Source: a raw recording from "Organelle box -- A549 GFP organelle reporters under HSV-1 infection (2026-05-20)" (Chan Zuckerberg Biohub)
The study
Live A549 human lung adenocarcinoma cells, each well carrying one GFP-tagged organelle marker, were left uninfected or infected with mCherry-tagged herpes simplex virus 1 (HSV-1) at MOI 3 and imaged every 3 h on a spinning-disk confocal. For this marker, 9 uninfected and 16 infected fields were filmed.

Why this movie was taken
It is one uninfected control field, for comparison with infected well B4; it was not chosen for what it shows. Top left: GFP-VPS35 (retromer/endosome marker), a maximum projection that may not span the cells' whole depth. Top right: label-free phase, one plane. Bottom left: the virus's mCherry channel, one plane; no virus was added here. Bottom right: Hoechst (DNA), one plane. Eight frames, at 0, 3, 6, 9, 12, 15, 18 and 21 h after virus was added to the infected wells; 0.349 µm per pixel. Cells can move, divide or detach unseen between frames. Fluorescence is shown with gamma 0.7 and fixed contrast; the brightest parts can saturate. Bleaching, drift and focus are uncorrected. Fields of one well may overlap and are not independent replicates.

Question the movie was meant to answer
Without virus, do the VPS35 signal, the cells and their nuclei change over 21 h, and if so how?

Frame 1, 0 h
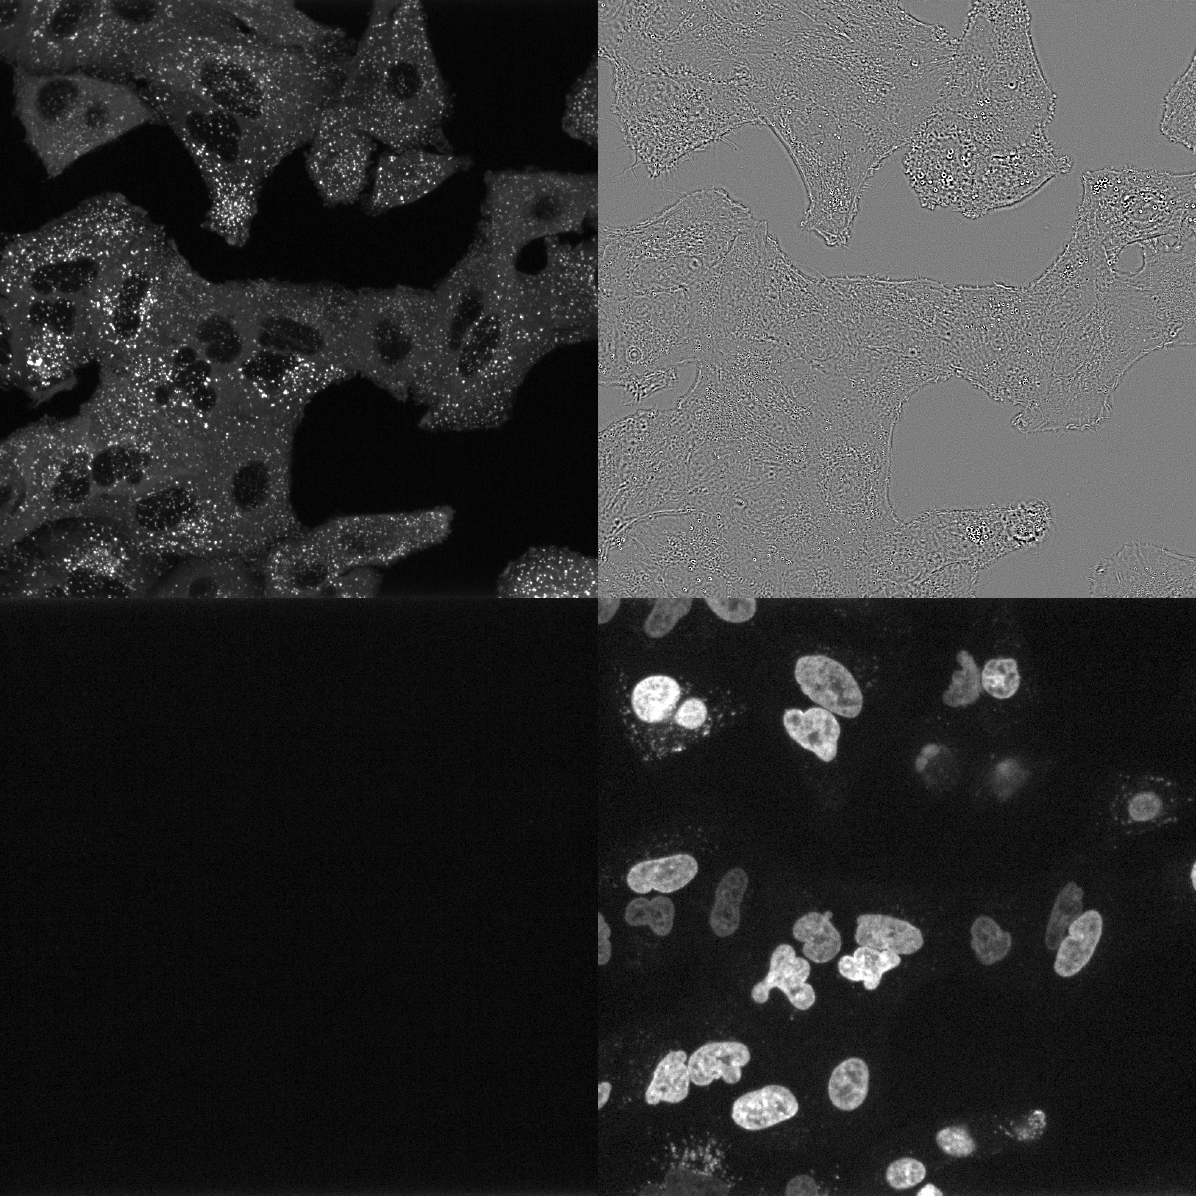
These A549 cells carry GFP on VPS35, the core of retromer. From other work, VPS35 with VPS26 and VPS29 is recruited from the cytosol to endosomes, partly by Rab7 and SNX3, where it sorts receptors away from lysosomal degradation and back to the Golgi or plasma membrane. This well received no virus, so it tests how much retromer, cell shape and nuclei change over 21 h of culture and imaging alone.

At the start, retromer is in its expected two pools: many endosomal puncta over a dim cytosolic haze, with nuclei standing out as dark holes. Puncta scatter through most cells but crowd beside some nuclei and in a few narrow cell ends, and both their number and the haze vary between cells, probably reflecting uneven reporter expression and endosomal load. The cells are spread in flat, connected sheets with open substrate to grow or migrate into; a few thicker, granular cells sit at the edges. Nuclei are mostly in interphase, with textured chromatin and no clear mitotic figure. Several are lobed, and some closely paired, so some cells may be binucleate. Hoechst specks around a few nuclei could be dye in lysosomes or mitochondrial DNA. The mCherry channel is blank, as expected without virus.

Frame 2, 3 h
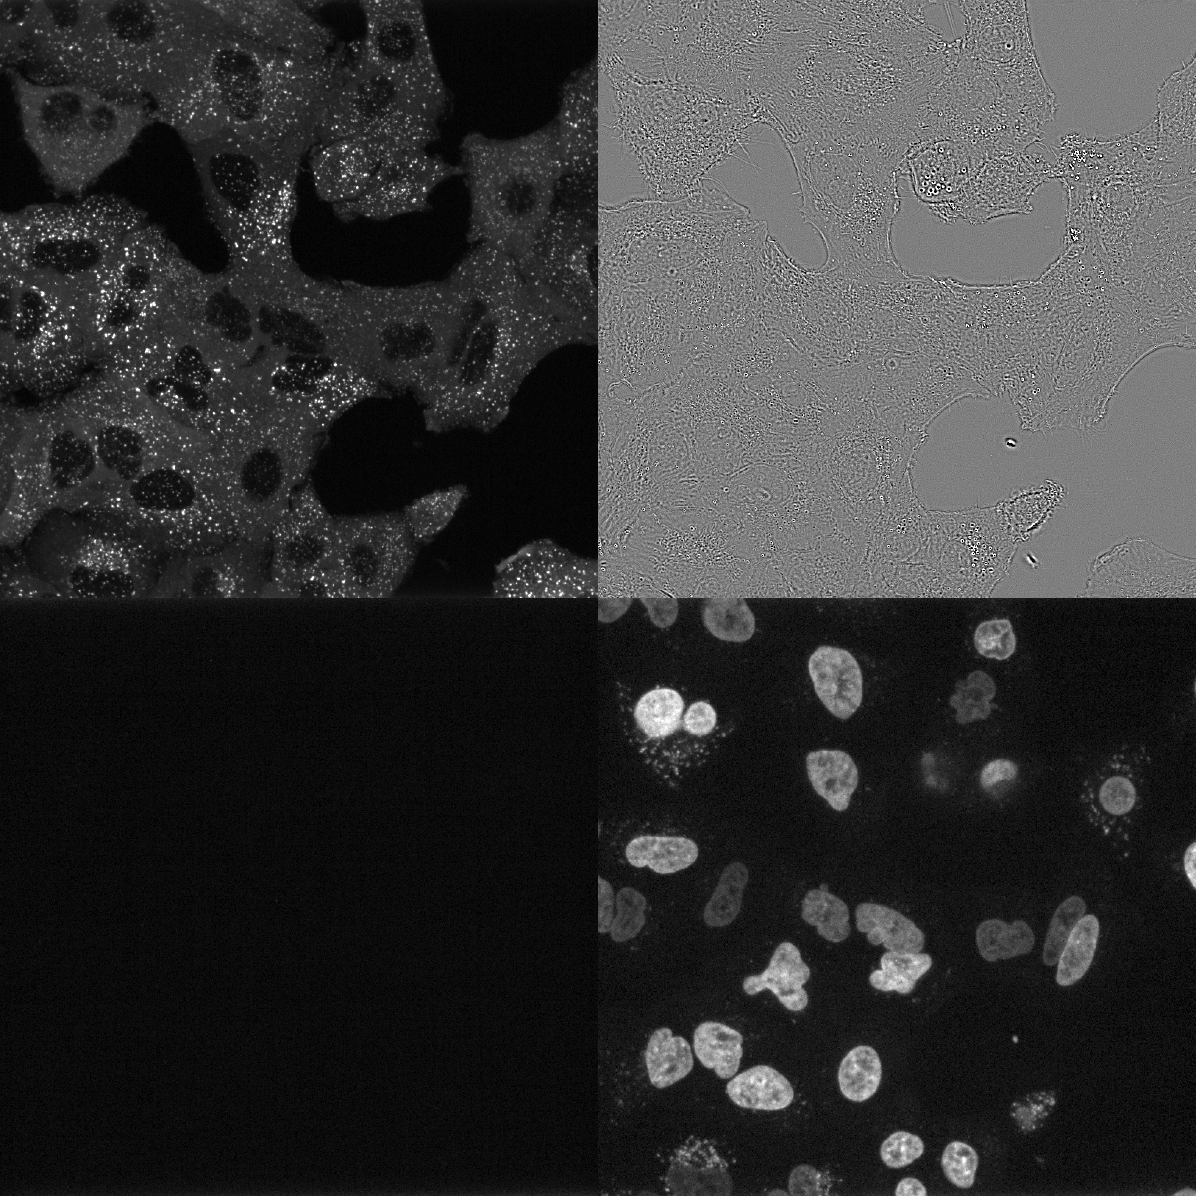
Without virus, the A549 cells are spreading and migrating into the free substrate, closing gaps in the sheet. The tapered cell end packed with retromer puncta has advanced and joined the sheet below, and a cell on the other side of the gap has reached the upper group, almost enclosing a bare patch. This probably reflects actin-driven protrusion followed by new cell-cell contacts, though the steps fell between frames.

Retromer keeps its pattern of puncta over cytosolic haze. The clump beside the nuclei at the left edge has loosened, but the crowd in the advancing cell remains, now beside a nucleus. Endosomes are probably being repositioned along microtubules as cells change shape, with no sign of wholesale retromer release.

The nuclei of one upper pair have moved about 15 µm further apart, so binucleation now looks less likely there. The three-lobed nucleus largely keeps its form across these 3 h; another has become rounder. No mitotic figures or mCherry signal appear.

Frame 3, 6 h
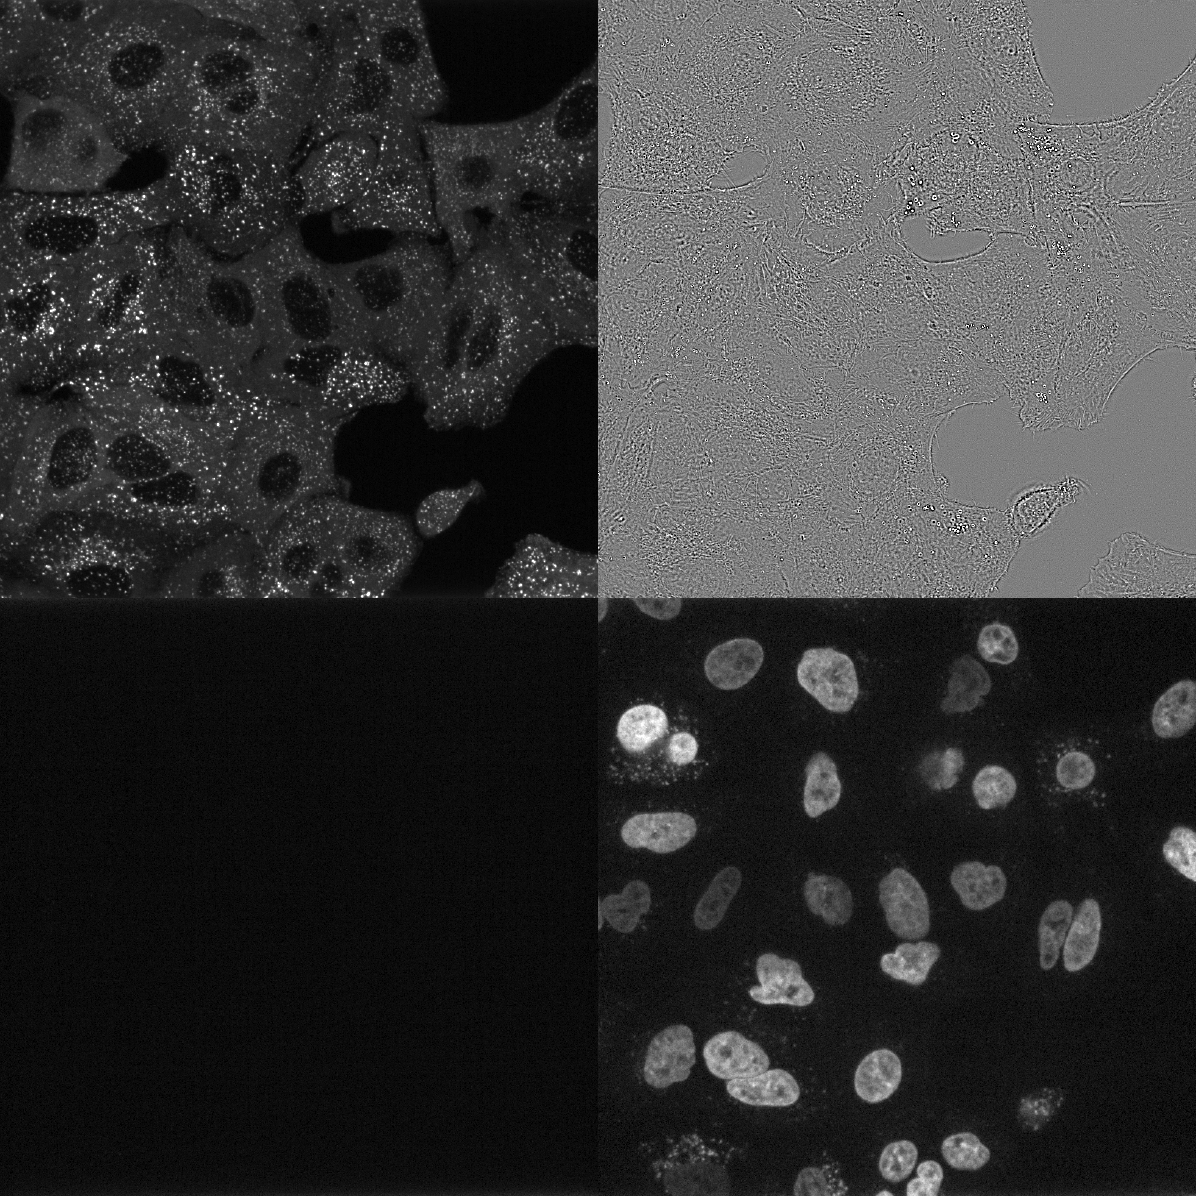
The uninfected A549 cells continue to close the sheet: the left gap has shrunk to a small remnant, the nearly enclosed bare patch has lost almost 80% of its area (about 1,600 to 350 µm²), and cells at the right have spread across the notch toward the upper group. The thick, granular cell above the patch has flattened, and a nucleus there that was a partial crescent is now a full disc, probably as it settled into the imaged plane, though a focus shift could contribute.

Retromer remains on puncta. The crowd in the cell that bridged the gap now spreads around its nucleus, while the clump in a cell end beside the lower gap persists, so endosomes reposition cell by cell.

The three-lobed nucleus has drawn in its arms but is still lobed; changing cytoskeletal forces may be reshaping it. The unequal upper-left nuclei moved together inside one cell outline, supporting binucleation. The small lower-right cell has rounded and pulled away from the sheet, showing Hoechst specks but no clear nucleus in this plane. No mitosis or mCherry appears.

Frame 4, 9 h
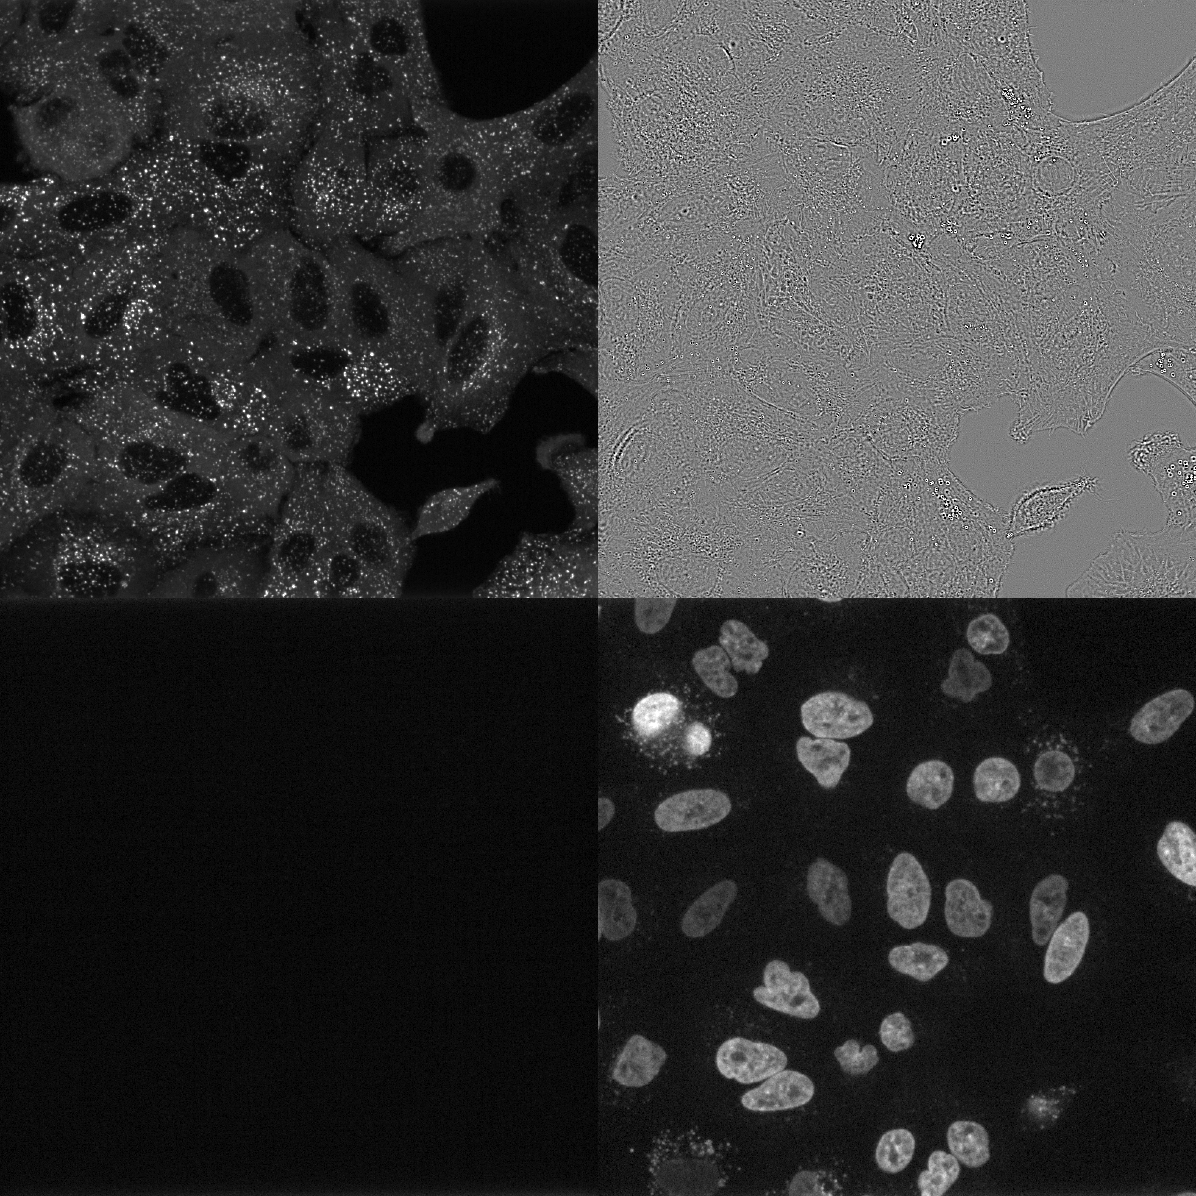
Two of these A549 cells have probably divided, so the uninfected sheet is now growing as well as spreading. Near the upper-left corner and in the lower middle of the sheet, one smooth oval nucleus has been replaced by two smaller ones, some lobed, as expected of daughters re-expanding in early G1. The lower pair is especially small, so that division may be more recent. Mitosis itself fell between frames. Nuclear fragmentation is less likely, because the surrounding cells stay spread and keep their retromer puncta.

Neighbouring cells have sealed the nearly enclosed bare patch, and the blurred nucleus above it is now a clear disc, consistent with that cell flattening. The bright binucleate cell has moved across the left remnant, exposing substrate behind it. The small detached cell has lengthened into a spindle, so its rounding was partly reversible.

Retromer remains punctate, including the persistent clump in one cell end, so division and migration have not disrupted its endosomal recruitment. mCherry stays blank.

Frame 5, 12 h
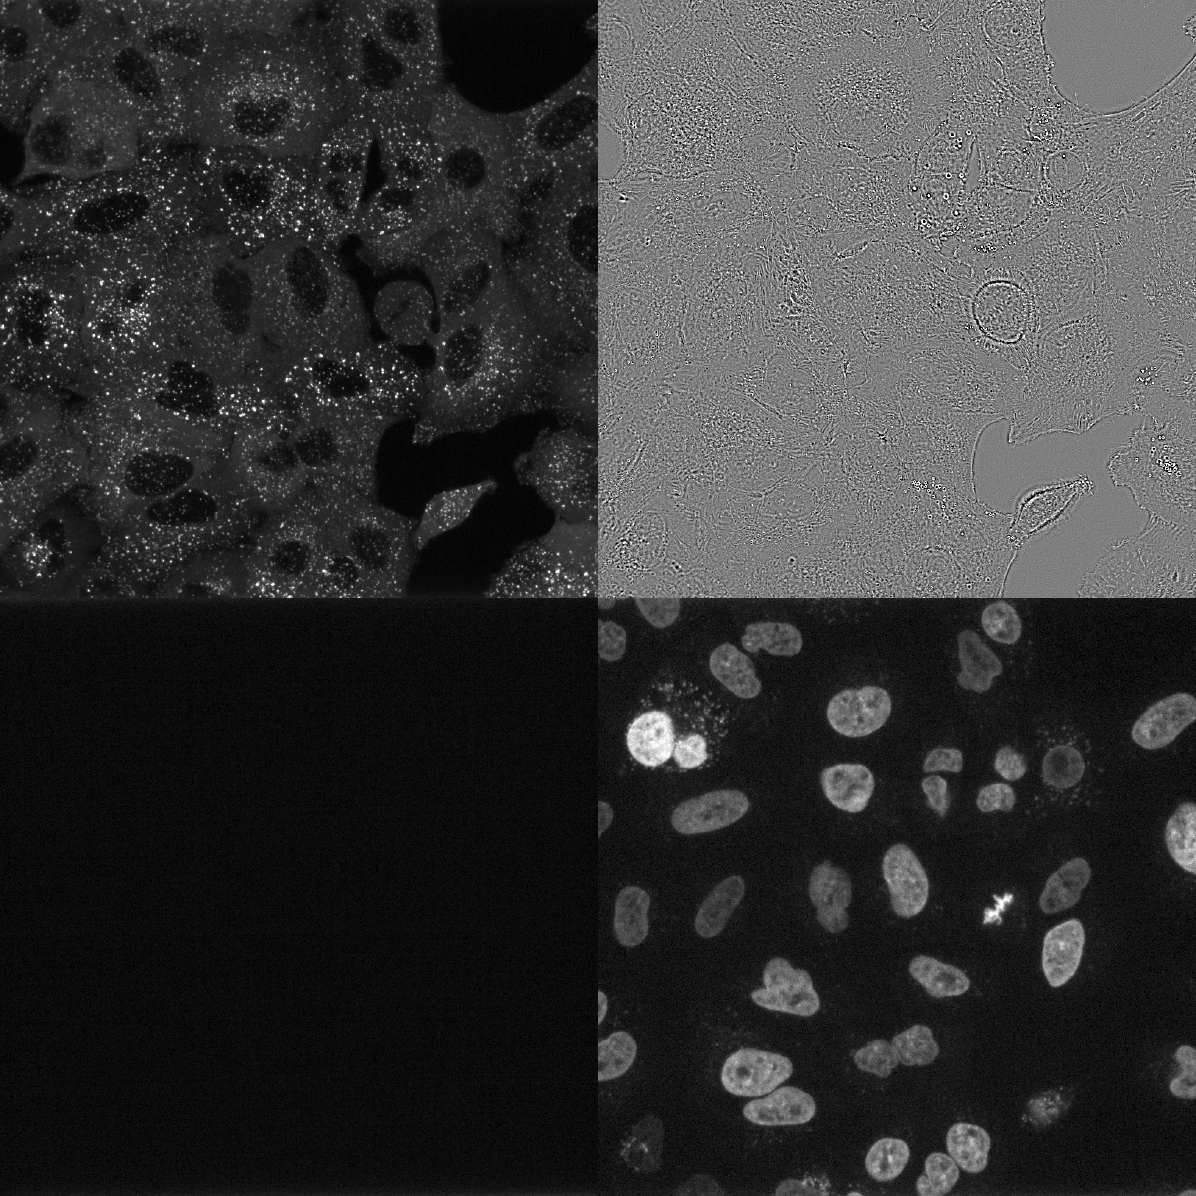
These uninfected A549 cells are now caught dividing. One cell in the middle of the sheet has replaced its interphase nucleus with a compact, irregular bar of chromosomes, consistent with metaphase or late prometaphase with some chromosomes not yet aligned. It has rounded and partly pulled away from its neighbours, exposing substrate around it. Its VPS35 is mostly haze with few distinct puncta, but its reporter was already dim at 9 h, so mitotic retromer release cannot be concluded.

Just above, four small nuclei stand where two round ones were, on either side of a new slit. Two neighbouring cells probably divided within the same 3 h, though division of a binucleate cell is possible. The earlier lower pair has enlarged, supporting re-expansion in G1.

The once-touching unequal pair in the upper sheet has separated, so these are probably two cells. Retromer stays punctate elsewhere, and the persistent clump has partly spread around its nucleus. mCherry remains blank.

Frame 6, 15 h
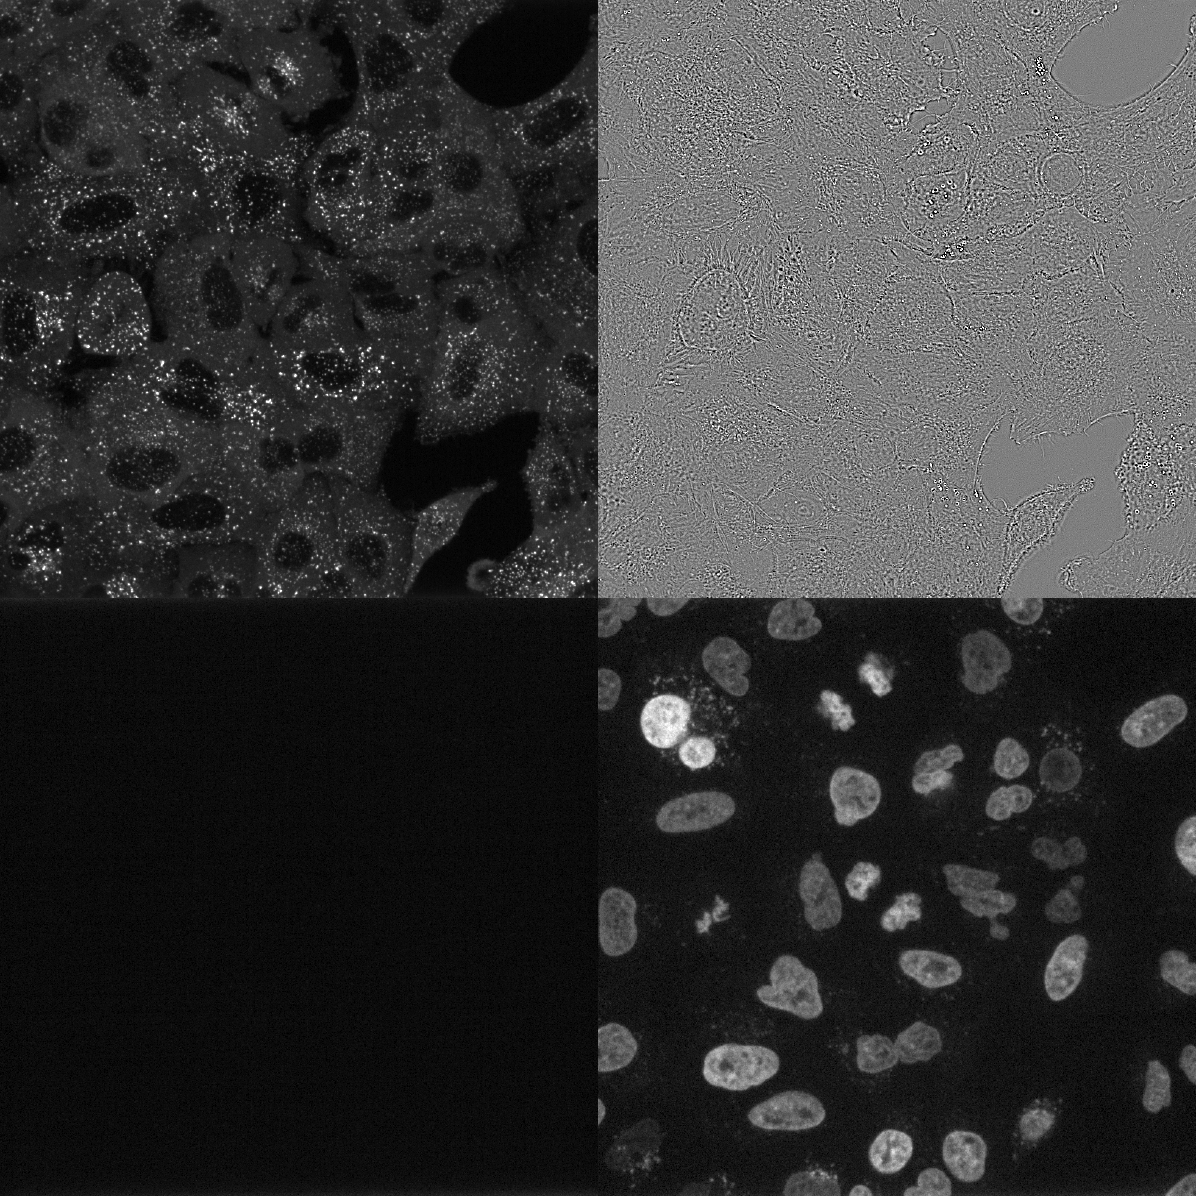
Division has become the main activity in this uninfected sheet. The cell in metaphase at 12 h has probably produced the two flattened, overlapping daughter nuclei now beside its old position. One carries a small round lobe on a thin neck, perhaps formed around a chromosome that lagged, which would fit the uneven plate seen earlier. Its dim neighbour has also been replaced by two small lobed nuclei. Two other interphase nuclei, one near the top and one mid-sheet, have each given way to a pair of compact, ragged chromatin masses, as in telophase before nuclei re-expand. A fifth cell, farther left, has rounded around an irregular metaphase-like plate.

That rounded cell keeps many VPS35 puncta, so wholesale retromer release is not required for mitosis here. In the upper telophase pair, puncta crowd beside each chromatin mass. Their mother already had such a crowd beside its nucleus at 12 h, so it has probably been shared between the daughters, perhaps by association with the centrosomes.

The right pair of the earlier four nuclei has enlarged and the slit has closed, consistent with daughters respreading in G1; the left pair lies pressed together. mCherry stays blank.

